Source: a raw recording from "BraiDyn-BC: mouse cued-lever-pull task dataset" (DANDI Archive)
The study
Water-restricted, head-fixed mice were trained over 15 sessions to pull a lever with the right forelimb within 1 s of a tone and hold it for a water drop, during wide-field calcium imaging of the dorsal cortex. The collection (25 mice) was made to relate cortex-wide activity to movement and to behavioural change during learning.

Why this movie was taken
It is one excerpt, not chosen for its content, from training day 13 of an awake male VGluT1-Cre::Ai162 mouse (118 days old). GCaMP6s in excitatory neurons, seen through the intact skull, reports population calcium, not single cells. Left panel: blue-excited fluorescence. Right panel: blue minus violet dF/F (reduced blood-flow signal, some remains on vessels) against each pixel's 25th percentile in the clip; -6.6% black, +16.4% white. Olfactory bulbs top, visual cortex bottom, left hemisphere left. 199 frames, 0-59.4 s, about 0.3 s each (9 raw frames averaged), so faster changes are blurred. No scale. Tones: 8.8, 15.4, 22.3, 42.3, 49.1 s (successful pulls); 38.0 s (pull too short); 3.8, 29.3 s (missed). Water: 9.4, 16.3, 23.1, 43.1, 49.8 s. Pulls and licks also occur outside rewarded trials, e.g. pulls at 31.9-34.1 and 53.1-57.1 s.

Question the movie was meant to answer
Does activity across the dorsal cortex change around tones, pulls, licking, water and other movement, and if so where and when?

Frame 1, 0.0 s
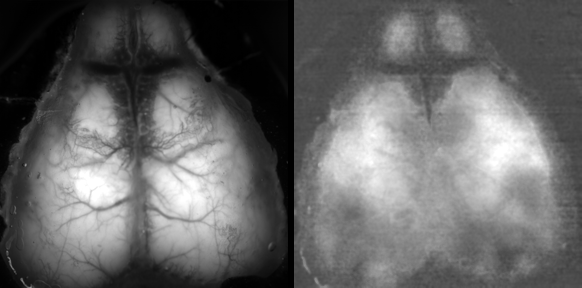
Glutamatergic neurons across both hemispheres of this awake mouse carry GCaMP6s, so each patch of dorsal cortex reports the summed calcium of many excitatory cell bodies, dendrites and axons, with upper layers probably weighing most. Frontal motor areas lie anteriorly, somatosensory cortex laterally, retrosplenial cortex along the midline behind them, and visual cortex at the back; the olfactory bulbs sit in front. Thalamic input, recurrent excitation and callosal links normally make these areas rise and fall together, often symmetrically. In a trained mouse, a tone must be turned into a right forelimb pull, a command expected to draw strongly on left motor cortex, followed by licking for water. The recording asks which areas join at each step.

The cortex is already active before the first tone at 3.8 s. Calcium is well above each pixel's low baseline in a bilateral band through lateral frontal and somatosensory cortex, strongest on the right, while medial frontal cortex near the midline and much of posterior cortex stay lower. The olfactory bulbs are moderately raised. This pattern could reflect face, whisker or limb movement, or the tail of earlier activity, since GCaMP6s decays slowly; one frame cannot separate these.

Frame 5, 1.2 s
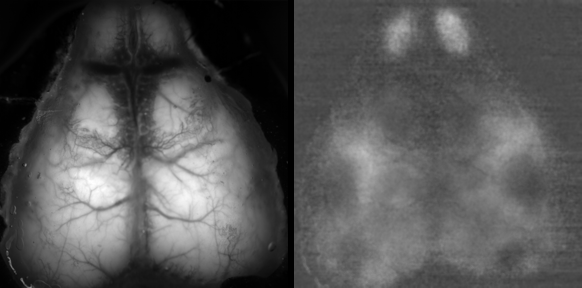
Frontal cortex falls quiet in both hemispheres over about a second, so the raised activity at the start was the end of a bout rather than a steady state. Calcium drops first and furthest in the frontal motor areas, and by 1.2 s they sit near their low baseline. A bilateral strip of somatosensory cortex fades more slowly and still stands out. The even, progressive fall halves in roughly 0.6 s, about what GCaMP6s clearance gives once firing drops (0.4-0.65 s in other GCaMP6s mice, PMC4177405), so spiking probably slowed at or before the first frames. The strip that lingers may still be receiving sensory input from the face or limbs, or may simply have started higher. Just behind and lateral to it, a patch in each hemisphere, possibly part of the barrel field, starts lower and falls almost to baseline, so the somatosensory map is not acting as one unit.

The olfactory bulbs run on a different clock: they brighten until about 0.6 s, while cortex is already falling, and are still well above baseline at 1.2 s. Their VGluT1 mitral and tufted cells are probably driven by sniffing or odour, which may outlast whatever drove the cortical bout. No tone has sounded yet.

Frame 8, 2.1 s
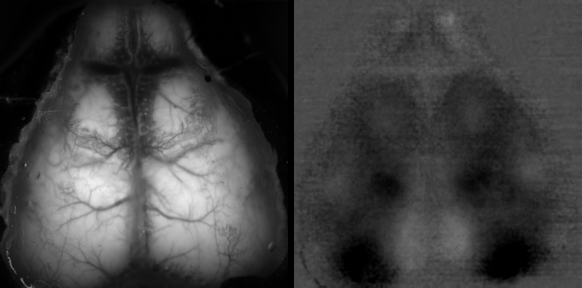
The quieting that began frontally now spreads over most of the dorsal cortex, so excitatory firing is probably falling in many areas together. The lingering somatosensory strips fade by 1.8 s, and by 2.1 s much of frontal and parietal cortex lies below its low baseline. Calcium falls furthest in paired patches of posterolateral visual cortex, which reach the bottom of the displayed range, and in a smaller pair more medially, perhaps hindlimb or trunk somatosensory cortex. This symmetry suggests shared thalamic, callosal or arousal-related control. The load sensor also drops from near its session average to a fifth of it from about 2 s, so the mouse falls still as its cortex quiets. In the medial pair the dip is already present in the blue-excited fluorescence, so the blood correction does not create it at this stage.

Retrosplenial and adjoining posteromedial cortex declines less and stays modestly active, so it is partly uncoupled from this lull.

The olfactory bulbs stay high through 1.8 s, then drop almost to baseline by 2.1 s, later than the cortex. So steep a loss is close to the fastest GCaMP6s clearance reported (half-decay about 0.4-0.65 s, PMC4177405), so bulb firing probably stopped abruptly, perhaps as sniffing slowed with the rest of the body.

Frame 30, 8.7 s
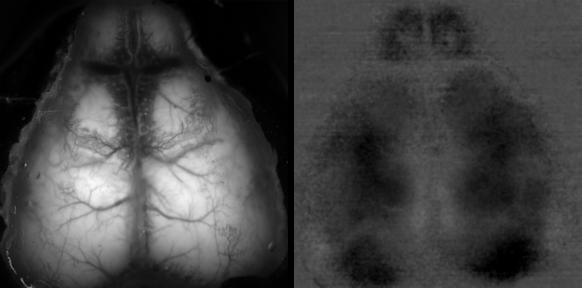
Most of the dorsal cortex stays in a low-firing state through the missed tone, while one pair of frontal areas acts separately. The body is almost still from 2 to 8 s by the load sensor. Calcium sits at the bottom of the displayed range across posterior somatosensory and visual cortex from about 2.4 to 3.6 s, and incomplete blood correction probably deepens it. Retrosplenial cortex has now fallen too, so its earlier holdout was more likely a lag than lasting uncoupling.

Anterolateral frontal cortex rises in both hemispheres from 3.0 s, before the 3.8 s tone, so the tone did not start it. It pulses at 3.9, 5.7 and, broadest and strongest, 6.9 s, and is gone by 8.1 s. It lies where tongue and jaw motor cortex is found, but no lick contact is recorded, so jaw or tongue movement short of the spout, waiting or preparation are the open readings.

From 4.2 s posterior and midline calcium partly recovers, but left motor cortex shows no selective rise, consistent with no pull. A small focus at the right posterolateral margin rises about 0.4 s after the tone and lasts just over a second, with a much weaker partner on the left; this could be an auditory cortical response.

The olfactory bulbs stay well below baseline until 6.9 s, then partly recover. Just before the next tone, the cortex is quiet, with no visible frontal build-up.

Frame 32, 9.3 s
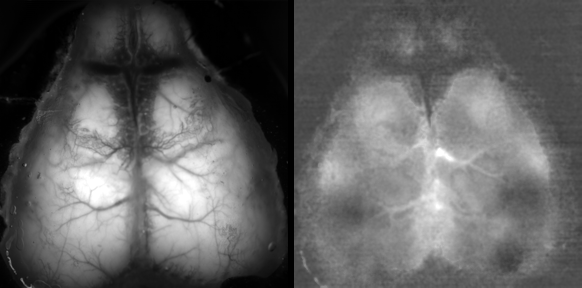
The cortex leaves its quiet state within about 0.3 s of the 8.8 s tone, as the mouse prepares and makes a successful pull. By 9.0 s calcium has risen in both hemispheres in retrosplenial and medial cortex, in paired frontal motor patches and in a lateral patch on each side, perhaps face or secondary somatosensory cortex. By 9.3 s most frontal and parietal cortex has joined, while posterolateral patches and a right visual spot lag. Water comes at 9.4 s, so reward delivery cannot have started this.

The missed tone evoked nothing this broad, so sound alone is probably insufficient. Arousal, the motor command, limb feedback and anticipatory licking could all contribute, and 0.3 s frames cannot order them. Left motor cortex shows no clear advantage despite the right-limb pull, perhaps because recruitment is widespread.

The olfactory bulbs recover only at 9.3 s, possibly with sniffing. The sharp vessel-shaped signal near the midline is probably residual blood or movement, which may also inflate the retrosplenial rise.

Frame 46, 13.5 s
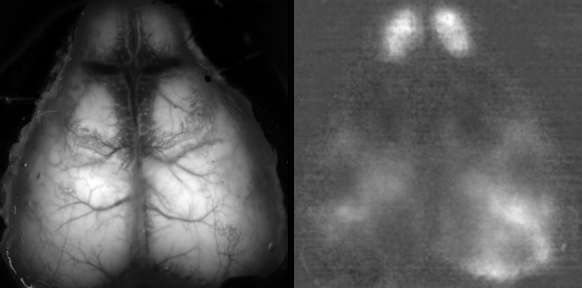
Recruitment peaks around water delivery, then moves from frontal to posterior cortex over about four seconds. At 9.9 s lateral frontal and somatosensory cortex are strongly active in both hemispheres, probably combining the pull, limb and face feedback and licking; paired medial frontal areas and the posterolateral patches reach much lower levels. The midline vessel signal is mostly gone by 11 s, supporting a blood or movement artefact.

Frontal calcium falls first, although the lever is still held until 11.7 s and licking lasts until 11.6 s. From 10.5 to 12.0 s paired medial parietal patches, perhaps hindlimb or trunk somatosensory cortex, stand out, with a second spot anterolateral to the right one. The left patch and the left lateral parietal cortex rise again at 11.7-12.0 s, just as the lever is let go. Holding, licking and release can therefore supply the continued input; slow GCaMP6s decay alone cannot.

By 13.5 s frontal cortex is quiet, while activity rises posterolaterally and rings a lower centre in right visual cortex, perhaps higher visual areas. The left side is much weaker, so this phase is not simply global arousal.

The olfactory bulbs become strongly active by 10.8 s and stay so as the cortex declines, consistent with sniffing that continues through drinking and beyond it.

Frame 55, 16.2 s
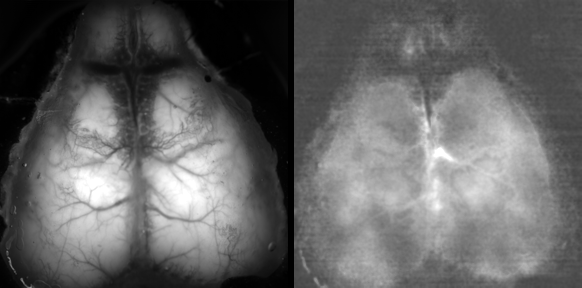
The cortex moves from a patchy lull to broad activity about half a second after the 15.4 s tone, before the lever has moved. First, the right visual ring fades and lateral frontal and somatosensory areas dip in both hemispheres, lowest at 14.1-14.4 s. Frontal cortex recovers by 14.7-15.0 s, before the tone, and the somatosensory dips only partly, while the paired medial parietal patches persist, so the lull is not uniform.

Around the tone, a band from left lateral parietal to posterior visual cortex rises faintly, clearer at 15.6 s. By 15.9 s nearly the whole cortex has joined, ahead of the recorded pull (16.1 s), first lick (16.2 s) and water (16.3 s); it then climbs to a peak at 16.5 s. The start therefore points to tone-triggered preparation, arousal or movement too small for the sensors, and the peak adds pull, licking and feedback. Left motor cortex still shows no advantage. The sharp midline vessel signal returns with the rise at 15.9 s, so blood or movement already accompanies it and adds to the medial increase.

The olfactory bulbs fall from strongly active at 13.5 s to below baseline by 14.4 s, about as fast as GCaMP6s can clear (PMC4177405), so their drive probably stops abruptly. Their streaky recovery at 16.2 s, shaped like vessels, is less trustworthy.

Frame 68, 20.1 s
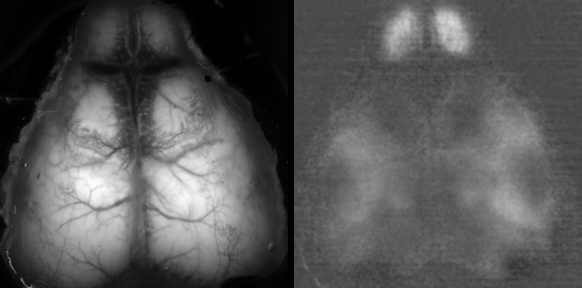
The cortex follows the second reward with much the same sequence as the first, so the order is probably tied to the pull and drinking. Calcium peaks at 16.5-16.8 s, just after water, in the paired medial parietal patches and the spot anterolateral to the right one, probably limb or trunk somatosensory cortex. The right side is stronger although the right forelimb pulls, which suggests feedback from the left limbs or posture, or a bilateral state, rather than the pulling limb alone.

Activity falls to a trough at about 17.7-18.0 s, then rises a second time: both parietal areas climb again at 18.3-18.6 s, as licking stops (18.3 s) and the lever is released (18.6 s), and the midline vessel signal returns with them. This is renewed firing, not slow decay, and may reflect limb movement at release or a shift of posture; the frontal areas take little part. By 20.1 s the parietal areas have faded, leaving lateral somatosensory strips around a low patch, as at 1.2 s, and a stronger right posterolateral focus. The posterior shift thus recurs, without the clear visual ring.

The olfactory bulbs again rise as cortex declines, peaking around 18.9-19.5 s, consistent with sniffing after reward.

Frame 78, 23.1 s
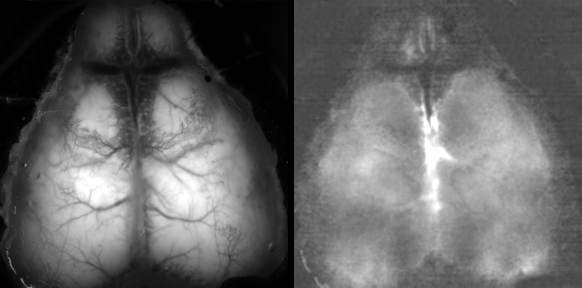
The cortex sinks into another lull, then is recruited rapidly on both sides in the third rewarded trial, starting before the lever moves. The somatosensory strips fade first, the right lateral one lasting longest. Meanwhile left visual cortex rises at 20.7 s and stays active to 21.9 s, and from 21.6 s paired posteromedial areas, probably retrosplenial or medial visual, join faintly. The earlier posterior phases favoured the right, so this activity is not tied to one hemisphere; visual input or internal state could drive it.

Just before the 22.3 s tone most areas are quiet. By 22.5 s weak calcium rises appear across frontal, lateral and posteromedial cortex, and by 22.8 s most areas are clearly up, as the first lick is recorded and just before the pull at 23.0 s. The rise thus begins before pull and water, while preparation, arousal or early licking can still explain it. At 23.1 s nearly everything is high, medial frontal cortex less so. A focus in left parietal cortex, possibly forelimb somatosensory, is then about one per cent above its right counterpart, the first hint of an advantage opposite the pulling limb.

The olfactory bulbs drop below baseline by 21.6 s, before the tone, so the pull did not cause it. The midline vessel signal again makes the medial rise unreliable.

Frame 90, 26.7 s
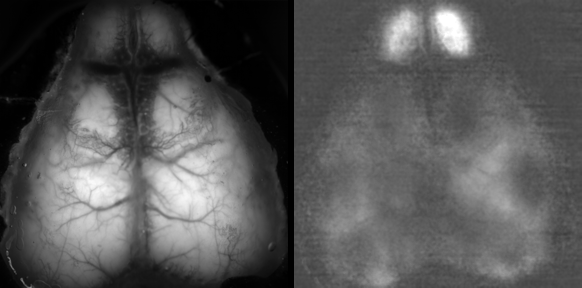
The cortex passes through the third reward in the now familiar order: near-global activity narrows to parietal and posterior areas while frontal cortex falls quiet. The left parietal advantage at 23.1 s has already reversed by 23.7 s, when the right anterolateral spot is strongest, so that hint of contralateral pull control was fleeting. This spot hands over to the right medial parietal patch by 25.2-25.5 s, which suggests shifting limb or trunk input, perhaps from posture or drinking, rather than simple calcium decay.

The right visual ring returns around a lower centre, clearest at 24.3-24.9 s while the mouse is still holding the lever and licking, so this phase recurs, though it was not clear after the second reward, and need not wait for movement to stop. A broad rebound at 25.2-25.8 s, strongest in the right medial parietal patch and with faint midline vessel signal, coincides with the last lick (25.1 s) and the release of the lever (25.4 s). A similar parietal rise accompanied the release at 18.6 s, so letting go, or the movement around it, probably drives it.

By 26.7 s a right parietal band and small posterior visual foci remain. The olfactory bulbs rise by 24.3 s and climb steeply from 25.8 s, again consistent with post-reward sniffing; the right stays stronger.

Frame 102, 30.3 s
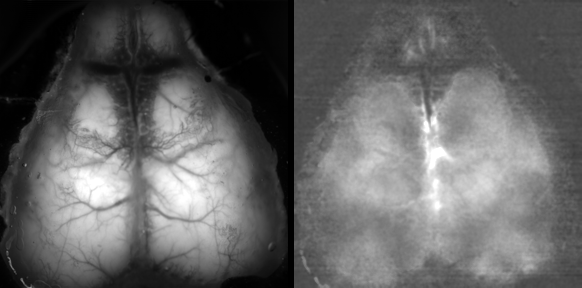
The cortex sinks into another lull, then activates broadly after the 29.3 s tone that counts as a miss, so widespread recruitment does not require a rewarded pull. The trial is not action-free, however: licking is recorded from 29.8 to 30.5 s and a brief pull at 30.3-30.5 s, about a second after the tone and apparently just too late. The right parietal band fades by 27.9 s, and left visual cortex falls well below its low baseline at 28.5 s while a small right visual focus persists. A right lateral parietal spot, possibly whisker cortex, rises by 29.1 s, before the tone.

The whole cortex starts to climb by 29.4 s, and by 29.7 s calcium is up in both hemispheres, with right-sided medial parietal and retrosplenial foci, before the first lick. By 30.3 s lateral frontal and somatosensory areas are stronger, while medial frontal cortex reaches a lower level. The 3.8 s miss, with no lick or pull, evoked nothing this broad; the difference fits preparation for a late response, with licking and the pull adding to it.

The sharp midline vessel signal appears at 29.4 s, ahead of most of the cortical rise, so blood or movement may contribute to the retrosplenial focus from the start. The olfactory bulbs fall below baseline by 28.5 s, before the tone; their streaky return is unreliable.

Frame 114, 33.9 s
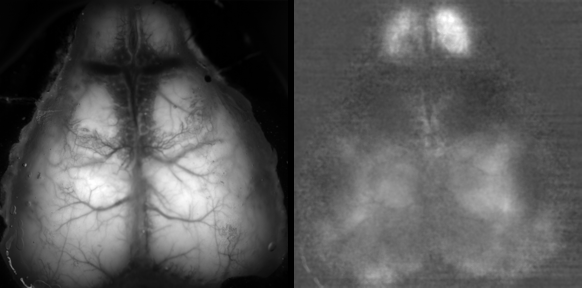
The cortex runs its familiar frontal-to-posterior sequence without any reward, so water cannot be necessary for it, although unrewarded licking and lever movement accompany it. Calcium peaks in both medial parietal patches at 30.9 s, about half a second after the brief late pull at 30.3-30.5 s, so limb feedback from that pull, licking and the raised body movement of these seconds are all likely drives. Activity stays high rather than lapsing, and peaks again at 31.8-32.1 s with a second lick bout (31.4-32.0 s) and pull (31.9-32.1 s). The anterolateral spots then strengthen on both sides, perhaps with forelimb somatosensory input.

Frontal motor cortex fades by 32.7 s and settles at or slightly below its low baseline by 33.3-33.9 s, while brief pulls still occur (33.2 and 34.1 s). Short pulls therefore need not keep its summed calcium high; a small active population, inhibition of neighbours or subcortical control could suffice. Right parietal cortex and a left posterior visual focus outlast it.

The olfactory bulbs rise by 31.5 s, dip at 32.1-32.4 s after the midline vessel signal returns, then become strongly active, more so on the right. The dip may be a blood or movement residual; the sustained rise fits sniffing, which evidently does not need water either.

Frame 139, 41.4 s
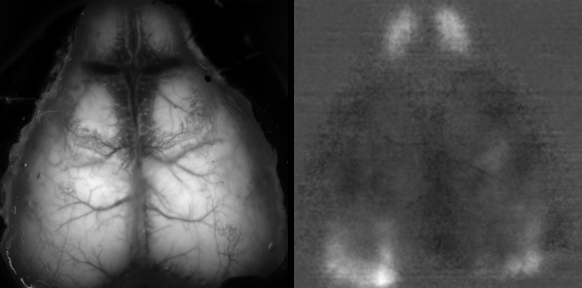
The cortex answers the too-short pull (38.5-39.0 s) much as it answers rewarded ones, so neither a completed hold nor water is needed for the broad response. First it sinks into a lull by 36.3 s, although a left posterior visual focus persists. From 37.5-37.8 s, just before the 38.0 s tone, lateral somatosensory cortex rises, mainly on the right, perhaps with whisker or limb movement.

Broad recruitment starts at 38.4 s, before the first lick (38.6 s), and by 39.0 s most areas are active in both hemispheres; medial frontal cortex rises as early as the rest but to a lower level. The sharp midline vessel signal is much weaker here than in the rewarded trials, so the widespread rise is mainly neuronal. The right anterolateral spot is strongest and, with the right medial parietal patch, outlasts the rest at 40.2 s. Once more the emphasis is ipsilateral to the pulling limb, favouring posture, left-limb feedback or general state over the pull command.

By 41.4 s most cortex is below its low baseline while posterior visual cortex rises on both sides. The left now has the stronger foci around a lower centre, so this pattern is not specific to the right; visual input or internal state could drive it.

The olfactory bulbs fade before the tone and are strong again by 39.6-40.2 s, about a second after the cortical peak, so their later rise needs no reward either.

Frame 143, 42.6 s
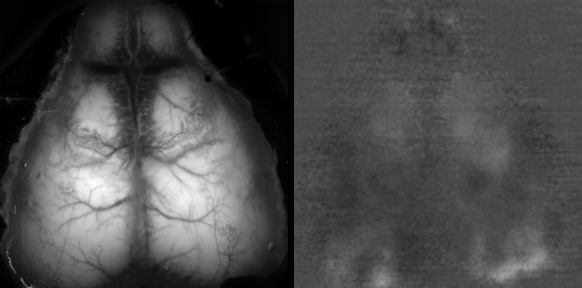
The cortex begins its next trial response in frontal motor areas, before the first lick and lever movement (both 43.0 s) and before water at 43.1 s. Calcium in paired frontal patches is only faintly up at 42.3 s, around the tone, and clearer by 42.6 s, slightly stronger on the right, so left motor cortex again shows no advantage. Retrosplenial cortex is still low and the midline vessel signal is absent, so this rise is probably neuronal, reflecting tone-triggered preparation, arousal or movement too small for the sensors. The right anterolateral spot was already active at 41.4 s and extends toward the frontal patch, while the parietal cortex just behind it stays low; the two areas can clearly be driven separately.

Posterior visual activity shifts sides: the left foci fade while a right posterior band strengthens, favouring changing visual input or local dynamics over one shared drive.

The olfactory bulbs stay strongly active through 42.0 s, then collapse by 42.3 s. The fall is close to the fastest GCaMP6s clearance reported (PMC4177405), so mitral and tufted drive probably ceases abruptly, perhaps because sniffing pauses at about the time of the tone.

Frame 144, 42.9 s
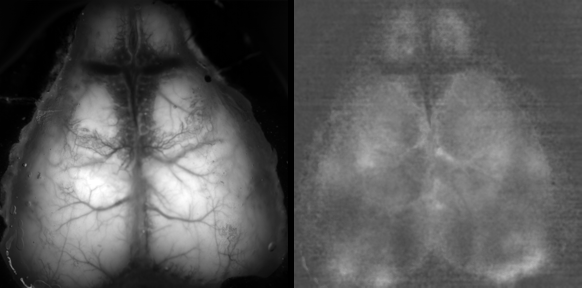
The cortex goes from a frontal start to near-global activity within one frame, around the pull and at about water delivery (43.1 s), so the frontal motor rise at 42.6 s led the wider recruitment by roughly 0.3 s. Calcium climbs in both hemispheres through frontal, lateral somatosensory and medial cortex, while left lateral parietal cortex and paired visual patches beside the midline lag. The right posterior visual band persists, apparently left over from the earlier phase.

Left parietal cortex, possibly forelimb somatosensory, now has a compact focus stronger than its right counterpart, reversing the balance at 42.6 s. A similar focus appeared at 23.1 s, so it is less likely to be chance than I suggested; feedback from the pulling right limb is a plausible source.

The sharp midline vessel signal returns, so the retrosplenial rise is again partly suspect. The olfactory bulbs recover abruptly with it, through sniffing or the same blood or motion residual.

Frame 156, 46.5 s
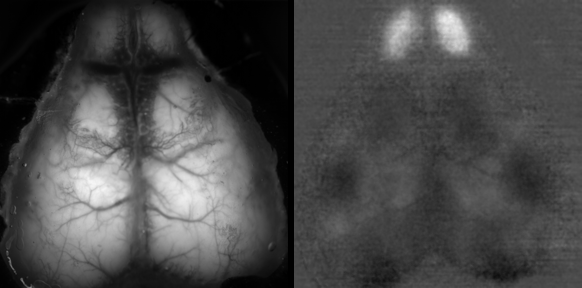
The cortex peaks just after water and then empties in a graded order, with medial parietal cortex outlasting frontal areas. At 43.5 s calcium is high in lateral frontal, somatosensory and medial parietal cortex of both hemispheres, and the left forelimb-like focus keeps a small lead until 43.8 s, about a second in all. By 44.1 s frontal areas are falling while the paired parietal patches stand out almost equally. The right patch then rises again at 45.0 s, just after licking stops and the lever is let go (44.6 s), as happened at the releases at 18.6 and 25.4 s, and by 45.3 s it dominates. Movement at release, left-limb input or posture could drive it.

Visual foci stay active through the peak, fade after 44.4 s, and their posterior margins fall below baseline by 46.2-46.5 s. The visual phase is therefore not an obligatory last step, as my frontal-to-posterior sequence implied.

A lateral patch on each side, possibly barrel cortex, dips below its surroundings, the right first, perhaps from reduced whisker input or local suppression. The olfactory bulbs rise steeply from 44.4 s, about a second after the cortical peak, and stay strong, again fitting sniffing as cortex quiets.

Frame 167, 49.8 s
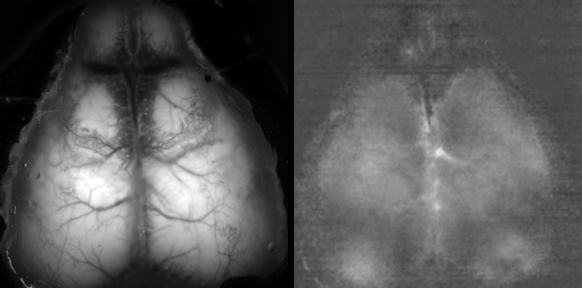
The cortex responds to the 49.1 s tone and pull (from 49.6 s) from a nearly flat state, after a separate right-biased episode has ended. From 47.7 s calcium rises in right frontal motor cortex and more faintly on the left, joined by a right lateral parietal patch, possibly whisker cortex, strongest at 48.6 s. Both fade by 49.2 s, and the load sensor shows little body movement, so they were probably brief whisking or spontaneous activity rather than a postural event or preparation held until the tone. The frontal rise at 42.6 s may therefore be less task-specific than I suggested.

At 49.5 s calcium is up in most areas at once, together with the sharp midline vessel signal. By 49.8 s, at about water delivery, most frontal and parietal cortex is active on both sides; medial frontal cortex joins at the same time but peaks lower and earlier. Left parietal cortex is again stronger than right, by about two per cent, as at 23.1 and 42.9 s, fitting right-limb feedback. Paired visual foci, already faint before the tone, strengthen with it, the left more.

The olfactory bulbs collapse by 48.0 s, well before the pull, and stay low until the midline vessel signal returns, so their streaky recovery is suspect.

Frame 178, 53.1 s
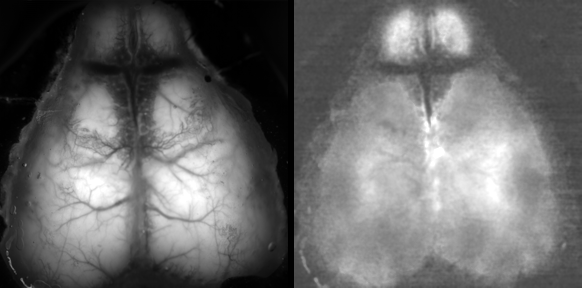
The cortex starts its usual post-reward decline but climbs back to near-global activity instead of sinking into a lull. The lever is still held throughout this decline, until 52.4 s, and licking lasts to 51.8 s. By 51.0 s frontal calcium has fallen, leaving the medial parietal patches, with the right joined to its anterolateral spot. The left parietal advantage is lost by 50.4 s, as in earlier trials.

From 51.3-51.6 s activity spreads again without a tone, first through frontal and parietal cortex, then along posterolateral bands into posterior visual cortex by 52.2-52.5 s. This first step falls at the end of licking and around lever release, with body movement more than twice its session average, so limb and postural movement can explain it and it is not clear preparation. The parietal part repeats the rise seen at earlier releases. At 53.1 s, as licking (53.0 s) and pulling resume, the signal jumps once more and nearly all areas are high, most strongly a right parietal strip beside a lower lateral patch, possibly barrel cortex.

The olfactory bulbs rise by 51.0 s and stay strong as cortex recovers and the midline vessel signal returns. Bulb and cortical activity therefore need not oppose each other, and that vessel signal need not accompany bulb collapse; sustained sniffing is likely.

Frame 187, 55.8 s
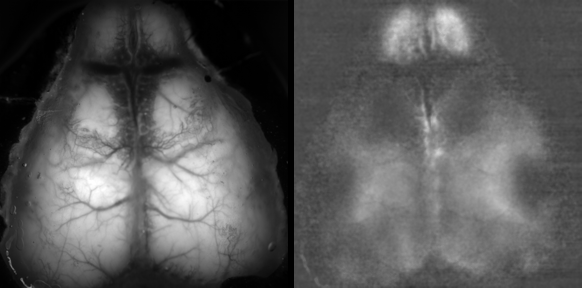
The cortex again withdraws frontally while recorded pulling continues (to 54.4 s, then 55.1-55.6 s), supporting the earlier inference that repeated pulls need not keep summed motor calcium high. Activity peaks at 53.4 s across both hemispheres, then falls unevenly. By 54.0-54.3 s the strongest activity lies in a left posterior visual focus and a right posterolateral band, as licking and the first pull end. These fade first, leaving right parietal cortex strongest at 54.9 s, so the wave does not simply run front to back; visual input or internal state could drive the posterior flare.

By 55.2-55.8 s paired frontal motor areas are low, and a lateral patch on each side, possibly barrel cortex, has darkened, the right more deeply. Active parietal cortex still borders it, so local inhibition or reduced whisker input is likelier than global quieting.

The midline vessel signal weakens by 54.0 s and strengthens again at 55.2 s, with the second pull and as frontal calcium falls, so it need not accompany broad recruitment; pull-related motion or blood flow probably contributes. The olfactory bulbs stay strongly active throughout, consistent with continued sniffing.

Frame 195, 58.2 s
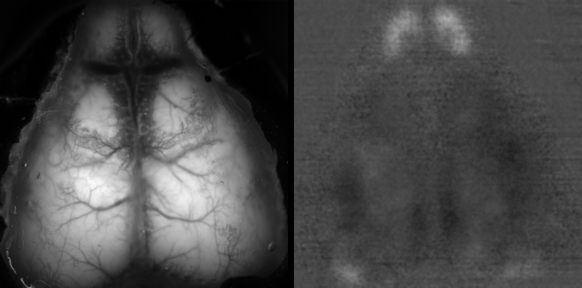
The cortex drops into another lull as the run of pulls ends at 57.1 s, probably as movement, its sensory feedback and arousal subside together: the load sensor falls from well above average before 58 s to almost still after it. Calcium in right parietal cortex is still high at 56.1 s, then declines, and by 57.3 s the left posterolateral band exceeds it, so the right-sided emphasis is again temporary. Most of the remaining activity is lost between 57.3 and 57.9 s, after the last pull.

Retrosplenial cortex dips early this time: paired patches beside the midline, deeper on the right, are darkening by 57.0 s and are among the lowest areas at 58.2 s. Its late fall at 2.1-3.3 s was therefore not a fixed order. Far posterior visual foci, stronger on the left, appear from 56.1 s and outlast the rest, suggesting separate visual or local drive.

The midline vessel signal disappears by 57.3 s, fitting pull-related motion or blood flow. The olfactory bulbs hold until 57.6 s, then fade by more than half within 0.6 s, medially first. They fall only after most cortical activity has gone, at a pace GCaMP6s clearance can explain, as if sniffing eased once the mouse fell still.

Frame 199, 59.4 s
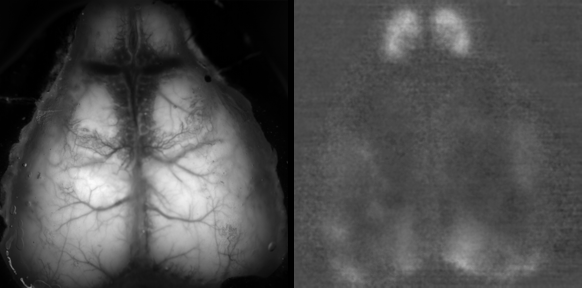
Visual cortex switches on in both hemispheres while frontal cortex stays quiet, about two seconds after the last pull and with no tone or water. At 58.8 s only weak foci have risen: a right lateral parietal spot, possibly whisker cortex, and a fainter left parietal one. By 59.1 s paired posteromedial visual areas are up and the retrosplenial dips have largely filled in. The right visual focus strengthens further by 59.4 s, overtaking the far-posterior left focus that led at 58.2 s. With the midline vessel signal absent, this is probably neuronal. Visual input or an internal state change could drive it; whisking might link it to the parietal spot.

The olfactory bulbs keep fading until 58.8 s, then jump at 59.1 s along with visual cortex. The fade was therefore a brief dip rather than a lasting end to sniffing. A renewed sniff or a shared arousal change could explain the coincidence, though one example cannot show coupling.

